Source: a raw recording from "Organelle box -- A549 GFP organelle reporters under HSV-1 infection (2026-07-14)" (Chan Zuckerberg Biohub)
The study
Live A549 human lung adenocarcinoma cells, each well carrying one GFP-tagged organelle marker, are left uninfected or given mCherry-tagged herpes simplex virus 1 (HSV-1) at MOI 3 and filmed on a spinning-disk confocal. For this marker there are 32 infected fields (wells C3, D3) and 18 uninfected fields (A3, B3).

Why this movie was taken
It is one infected field of a systematic collection, not chosen for what it shows. Top left: GFP, archive name ATG101 (autophagosome formation sites); the name is doubtful, as the pattern matches EDC4 (P-bodies) on other plates and two lines may have been swapped. Top right: label-free phase, one plane. Bottom left: viral mCherry, which fills infected cells, one plane. Bottom right: Hoechst (DNA), one plane. Seven frames, at 0, 3, 6, 9, 12, 15 and 18 h after virus was added; 0.351 µm per pixel. GFP is a maximum projection that may not span the cells' depth. Fluorescence is shown at gamma 0.7 with fixed contrast and can saturate; bleaching, drift and focus are uncorrected. Cells can move, divide or detach unseen between frames.

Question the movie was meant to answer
Do the GFP pattern, cell shape, nuclei and viral mCherry signal change over 18 h after virus is added, and if so when and in which cells?

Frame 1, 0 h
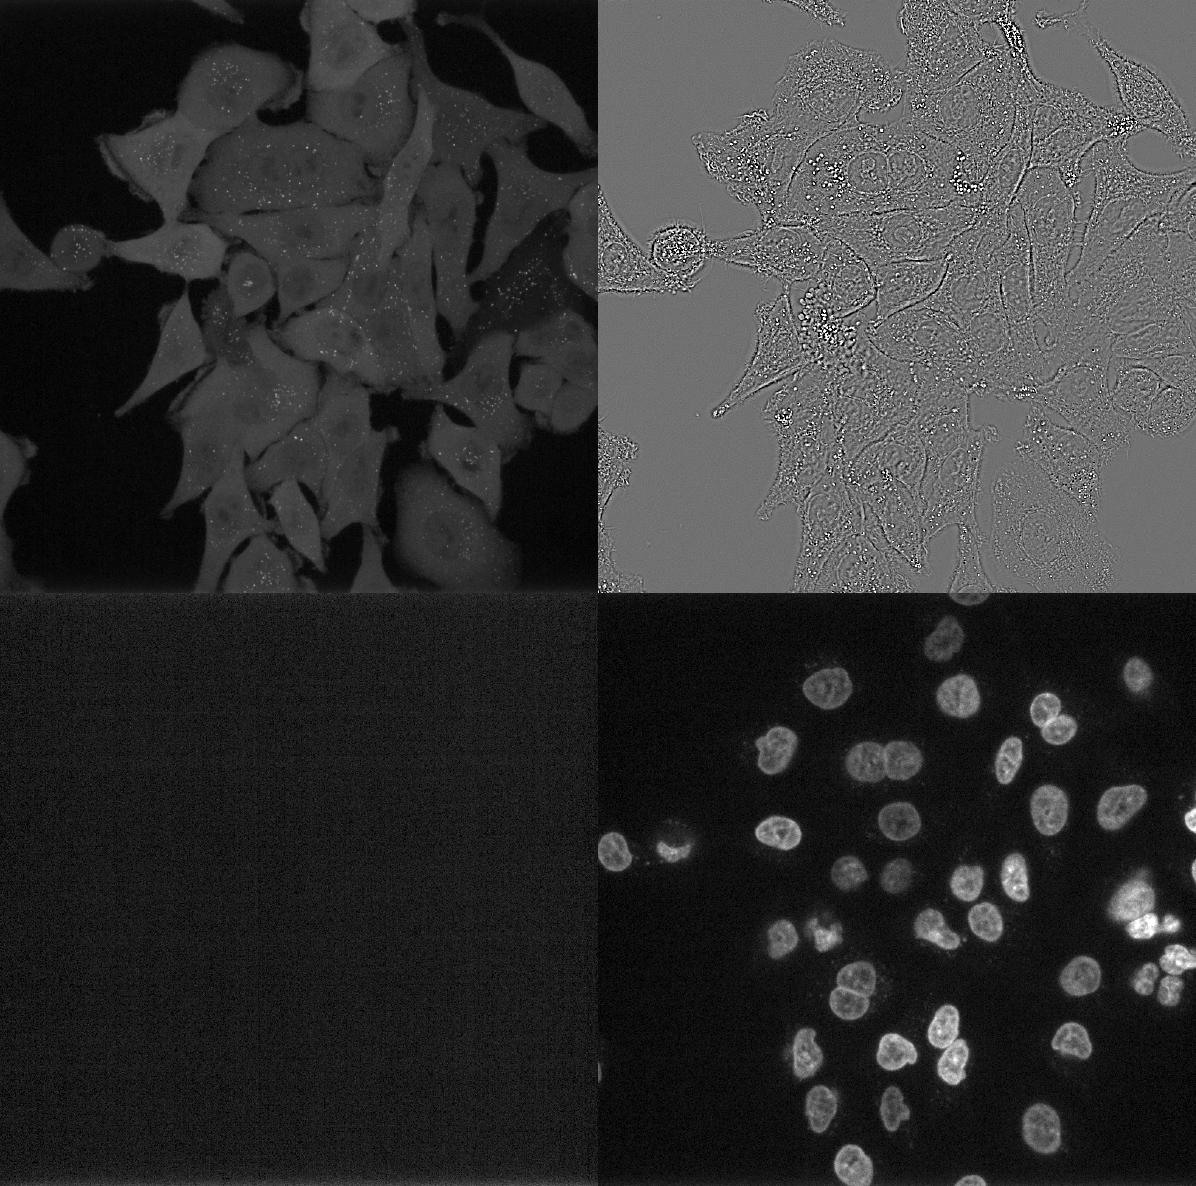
These A549 lung carcinoma cells form a loose epithelial patch and are about to show how a host cell's cytoplasm and nucleus are remodelled by HSV-1. In other work, the virus delivers its DNA to the nucleus within the first hours, expresses genes in a cascade, replicates its genome in nuclear compartments and shuts down much host mRNA. The mCherry should therefore report viral gene expression rather than entry. The GFP protein is diffuse in the cytoplasm with scattered small puncta, which could be ATG101 at autophagosome formation sites or EDC4 in P-bodies, where mRNA is decapped. Either could respond to infection, but the pattern alone does not settle its identity.

At 0 h the cells show no viral expression: mCherry is at background. Most are flat, spread and in contact, with smooth oval nuclei containing textured chromatin and dark nucleoli. The population is already uneven. Puncta number varies between cells, and one cell on the right has little diffuse GFP but many puncta. A few cells look abnormal before the virus could plausibly act: a rounded cell with a crescent-shaped nucleus, a vacuole-rich cell with an irregular nucleus, and several bright, lobed or fragmented nuclei near the right edge. These are pre-existing stress or division errors, probably, and should not be counted later as viral damage.

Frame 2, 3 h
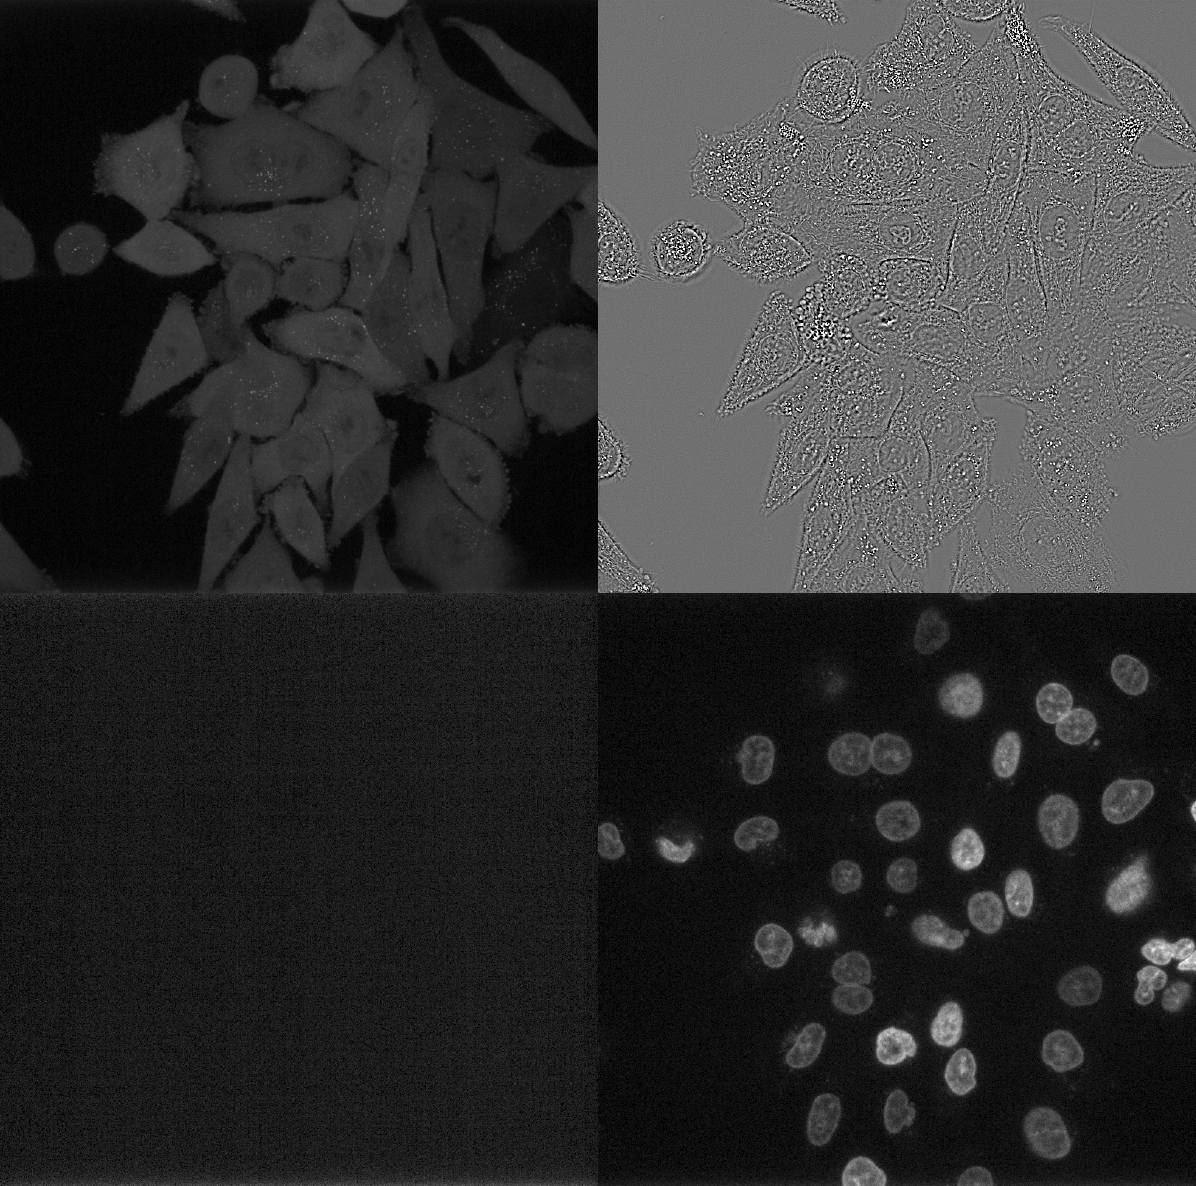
The cells have begun to pull in before detectable viral reporter expression, since mCherry is still at background everywhere. That fits a virus still in entry or early gene expression, with too little mCherry to see, but does not show which cells are infected. Many cells have narrowed into angular or spindle shapes with finely scalloped edges and have lost the ruffled margins they had at 0 h, suggesting retraction and weakening adhesion. Cells in uninfected wells hold or gain area over the same 3 h and keep ruffled edges, so the retraction belongs to the infected wells. One spread, puncta-rich cell in the upper patch has rounded up. Its DNA is now faint and blurred, probably because it has lifted out of the single Hoechst plane, so mitosis and early virus-induced rounding both remain possible.

GFP puncta fall to about half and become fainter in most cells, while diffuse GFP remains; the puncta-rich cell on the right keeps many. Uninfected fields lose a similar share of their puncta, so this drop is not a viral effect; recovery from handling or a focus change is likelier. Most nuclei remain intact and oval, without clear viral replication compartments.

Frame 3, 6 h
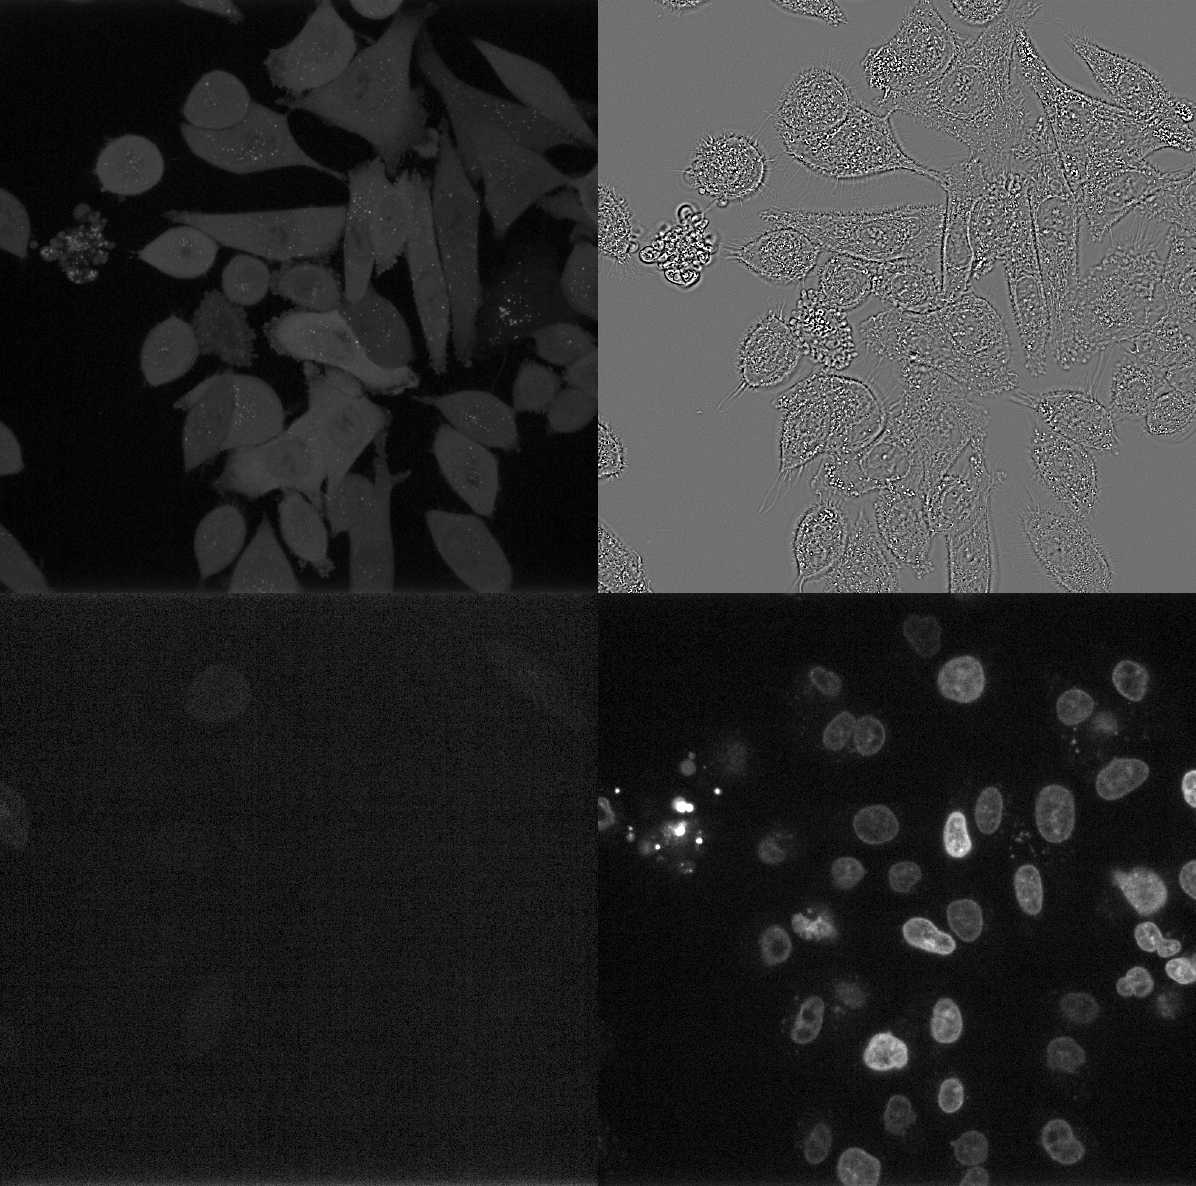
Viral gene expression has now become detectable in a few cells: mCherry rises just above background in the rounded cell of the upper patch, the upper-right spindle cell, a left-edge cell, a spindle cell of the lower patch and, barely, two more cells on the left. Several of their nuclei look hollowed, with DNA displaced toward the rim around dark areas. This fits growing viral replication compartments pushing host chromatin aside, though large nucleoli could contribute. The large lower-right cell and an oval cell at the patch's left side show similar hollows with no detectable mCherry, so nuclear remodelling can begin before the reporter is visible. The upper rounded cell has stayed round for 3 h and shows one small interphase nucleus, so early virus-induced rounding is now likelier than mitosis.

Retraction is far more widespread than mCherry. Many cells shrink to spindles or ovals trailing retraction fibres, and contacts open up, while uninfected cells keep spreading. Infection below reporter detection or a response to the inoculum or infected neighbours could cause this. The cell with the crescent nucleus has broken into blebs with condensed DNA fragments, probably apoptosis; because it was abnormal at 0 h and lacks mCherry, the virus need not be responsible. GFP puncta stay sparse in most cells, while the puncta-rich cell on the right keeps its puncta, now more clustered.

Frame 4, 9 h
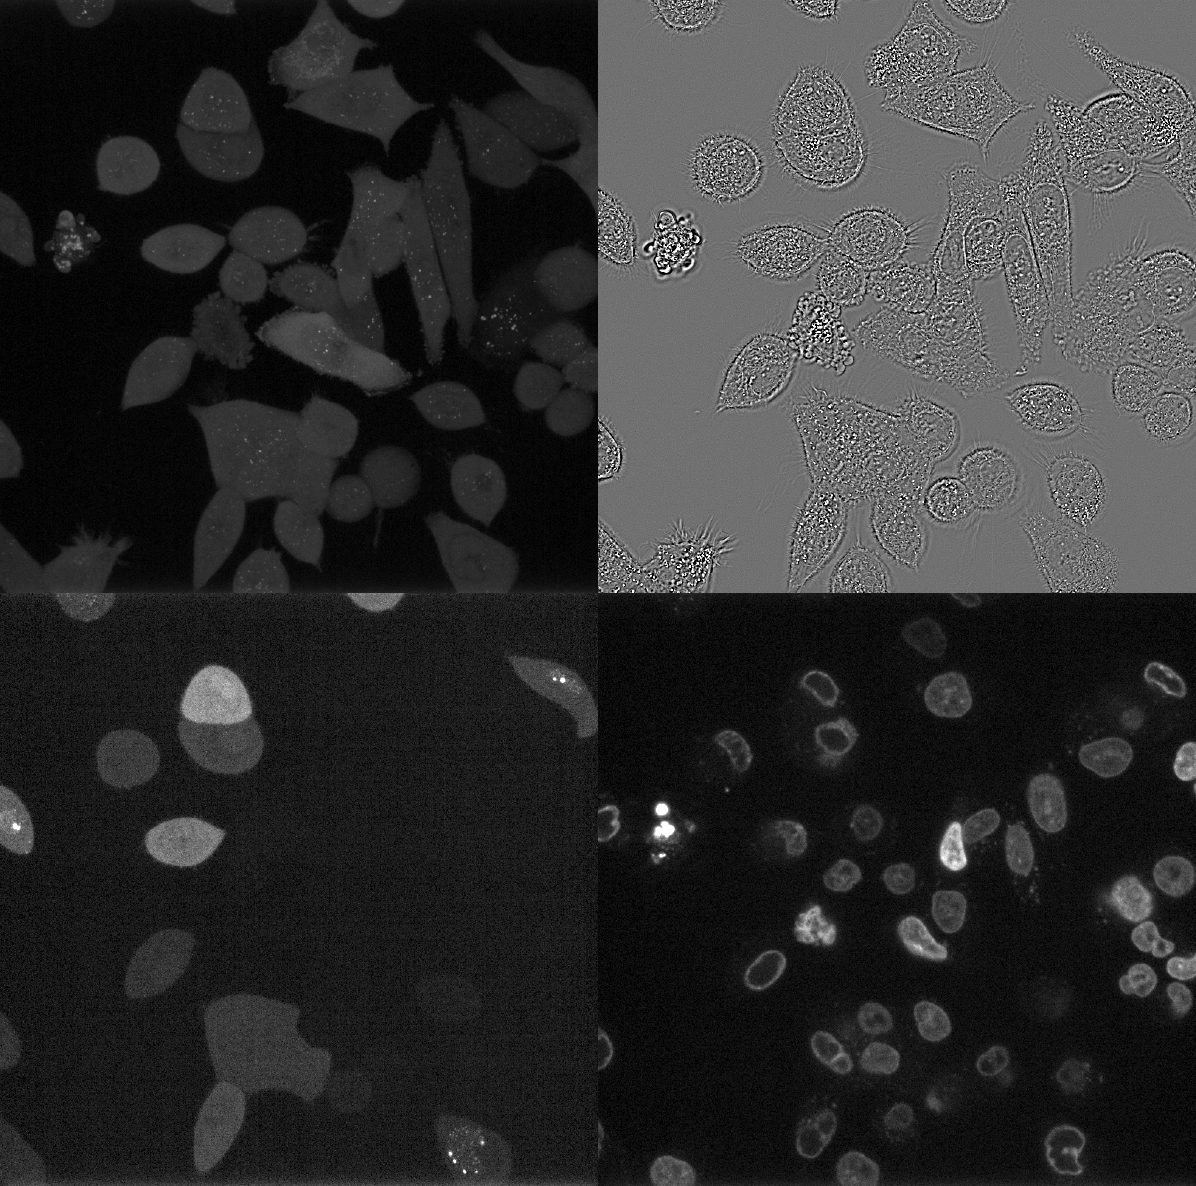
Infection has moved into strong viral gene expression: about a dozen cells now carry clear mCherry, led by the upper rounded cell, which makes mitosis an unlikely reason for its rounding. The positive cells differ in brightness, so the virus is probably progressing asynchronously. In many of them the DNA is a thin rim around a nearly empty interior, too large for nucleoli, which strongly supports replication compartments pushing host chromatin to the envelope. The left-edge, upper-right and lower-right positive cells also concentrate mCherry in bright foci over their nuclei, perhaps at sites of viral replication or assembly.

Several cells of the lower patch have probably fused: one even mCherry level now fills a single outline holding at least three nuclei, while an adjoining cell stays negative. One of those nuclei, from the lower-patch spindle that was positive at 6 h, is already hollow and others are still textured, as expected if an infected cell joined neighbours less advanced in infection. Viral glycoproteins can drive such fusion.

GFP puncta persist in the brightest cell and the fused one, so infection does not simply erase them. In the mCherry-negative upper cell at the top edge, GFP now forms a fine thread-like network around the nucleus. Many central and right-hand cells remain mCherry-negative with ordinary chromatin, including the puncta-rich cell.

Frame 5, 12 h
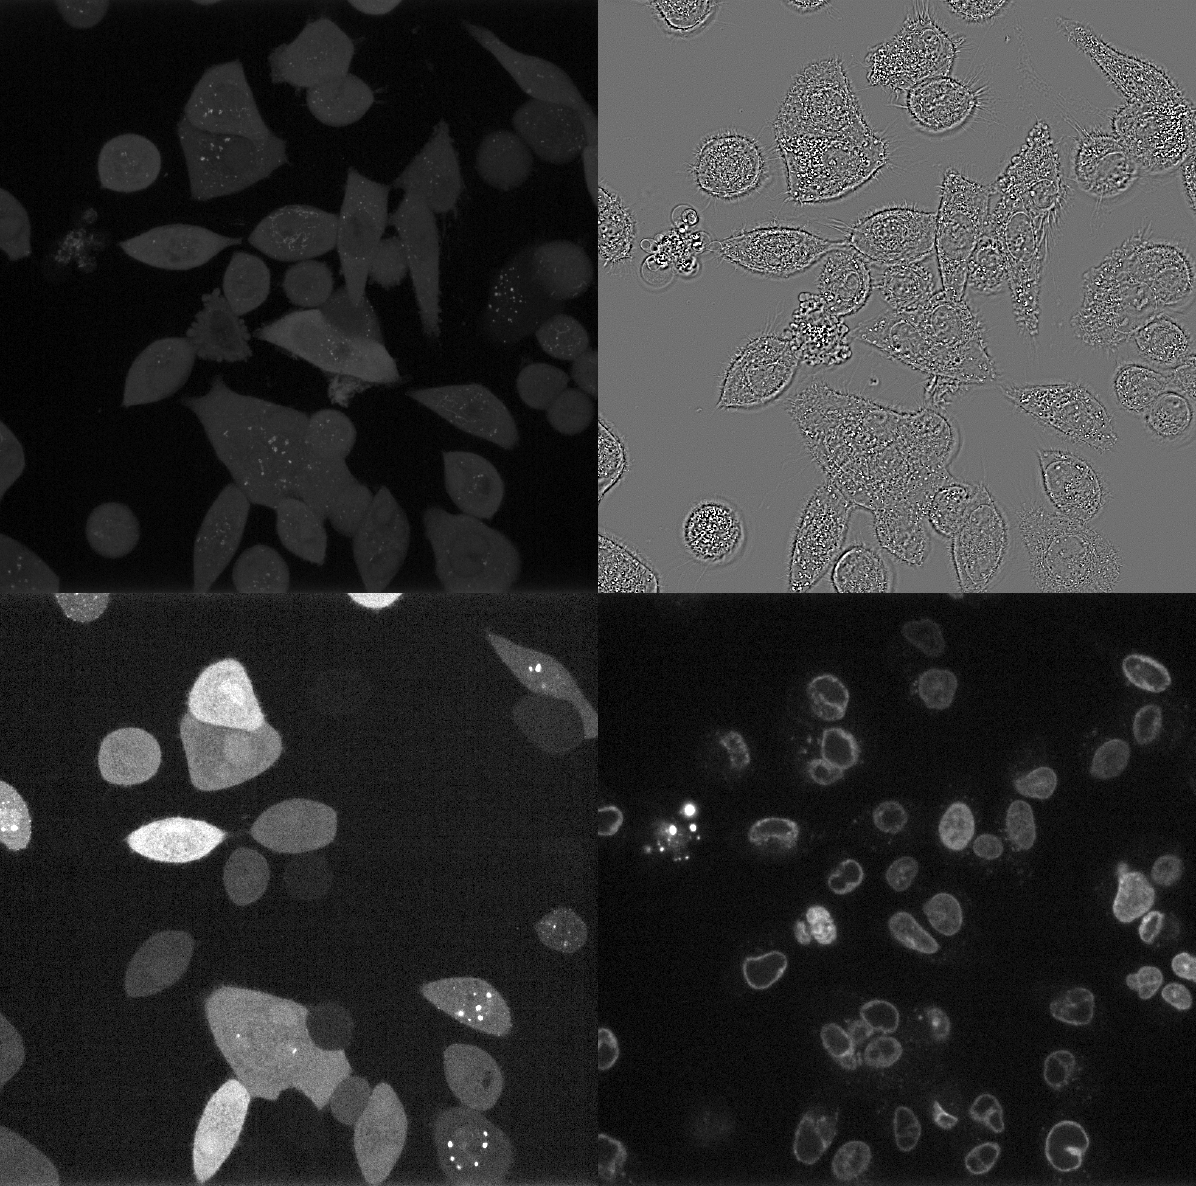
Infection is spreading through the patch's cells in staggered fashion: almost every mCherry-positive cell has brightened, and formerly negative cells in the centre and lower right have crossed detection. The lower cell of the pair at the top edge is only just above background and its chromatin is still textured. Their lag could reflect delayed gene expression or later infection; onset times more than 3 h apart occur even within one HSV-1 inoculation (PMC5671993). More nuclei now show thin DNA rims, including clustered nuclei of the probable fused cell, consistent with expanding replication compartments.

The lower-right spindle, barely positive at 9 h, already has large mCherry foci over its nucleus, whereas brighter upper cells have only diffuse signal. Foci therefore do not simply track reporter level. In the large lower-right cell, most foci lie just inside the nuclear rim, perhaps where viral protein collects near displaced chromatin.

The upper infected pair has spread again into angular shapes, so their rounding was not terminal. GFP puncta become brighter and more clustered in that pair and in the fused cell, suggesting coalescence or new assembly. In a newly positive central cell, the lower-right spindle and a small right-hand cell, GFP instead forms branching threads, which I did not find in uninfected fields. The mCherry-negative puncta-rich cell keeps its puncta, so puncta alone do not mark infection.

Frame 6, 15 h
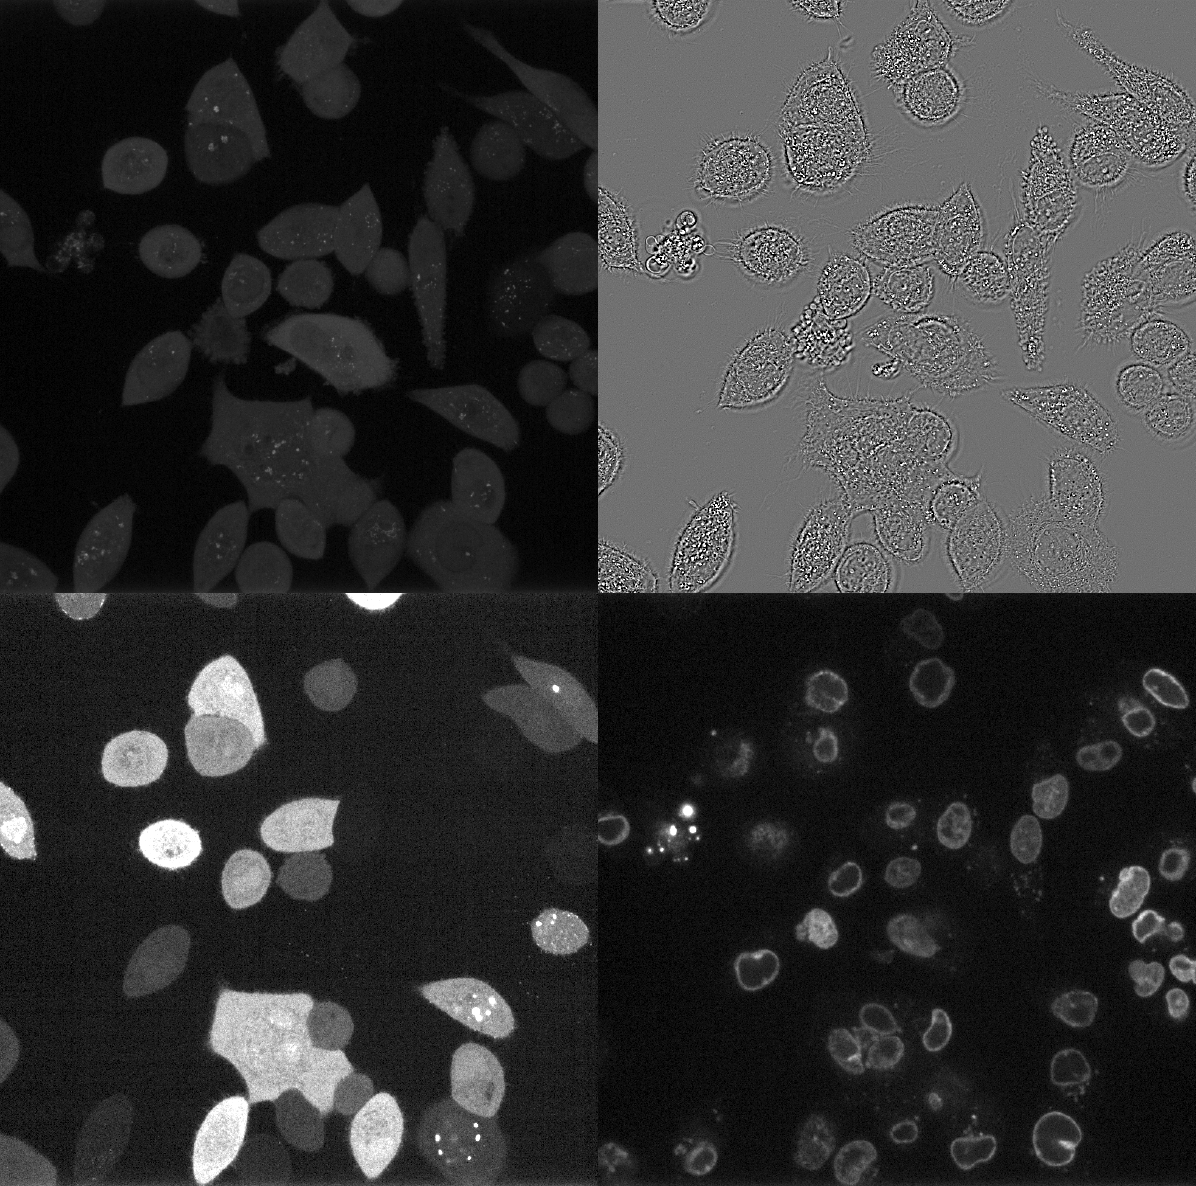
Viral expression is still intensifying and reaching more cells, and chromatin displacement accompanies it. The lower cell of the pair at the top edge rises from barely above background to clear mCherry, about tenfold, as its nucleus changes from textured to an enlarged, hollow rim, its section growing from about 170 to 220 µm². Replication compartments can therefore probably expand within one 3 h interval, just after the reporter first appears. The dim left-centre cell and the large lower-right cell also keep enlarging their hollow nuclei.

The very bright left-centre spindle has rounded up, its DNA now blurred, probably lifted from the Hoechst plane as adhesion fails. Rounding is not uniform: the dim cell beside the upper-right spindle elongates as it brightens. The lower cell of the upper infected pair has rounded again, while its partner stays angular. The fused cell brightens evenly and its outline becomes more indented without losing area, while its dimmer neighbours keep separate levels, so fusion has not reached them.

GFP puncta stay grouped near the fused cell's nuclei but become fewer in the lower cell of the upper infected pair, while they begin to increase in the dim upper-right cell, showing no single response. Several central cells remain mCherry-negative with textured nuclei, as does the puncta-rich cell, whose puncta look dimmer, perhaps from focus.

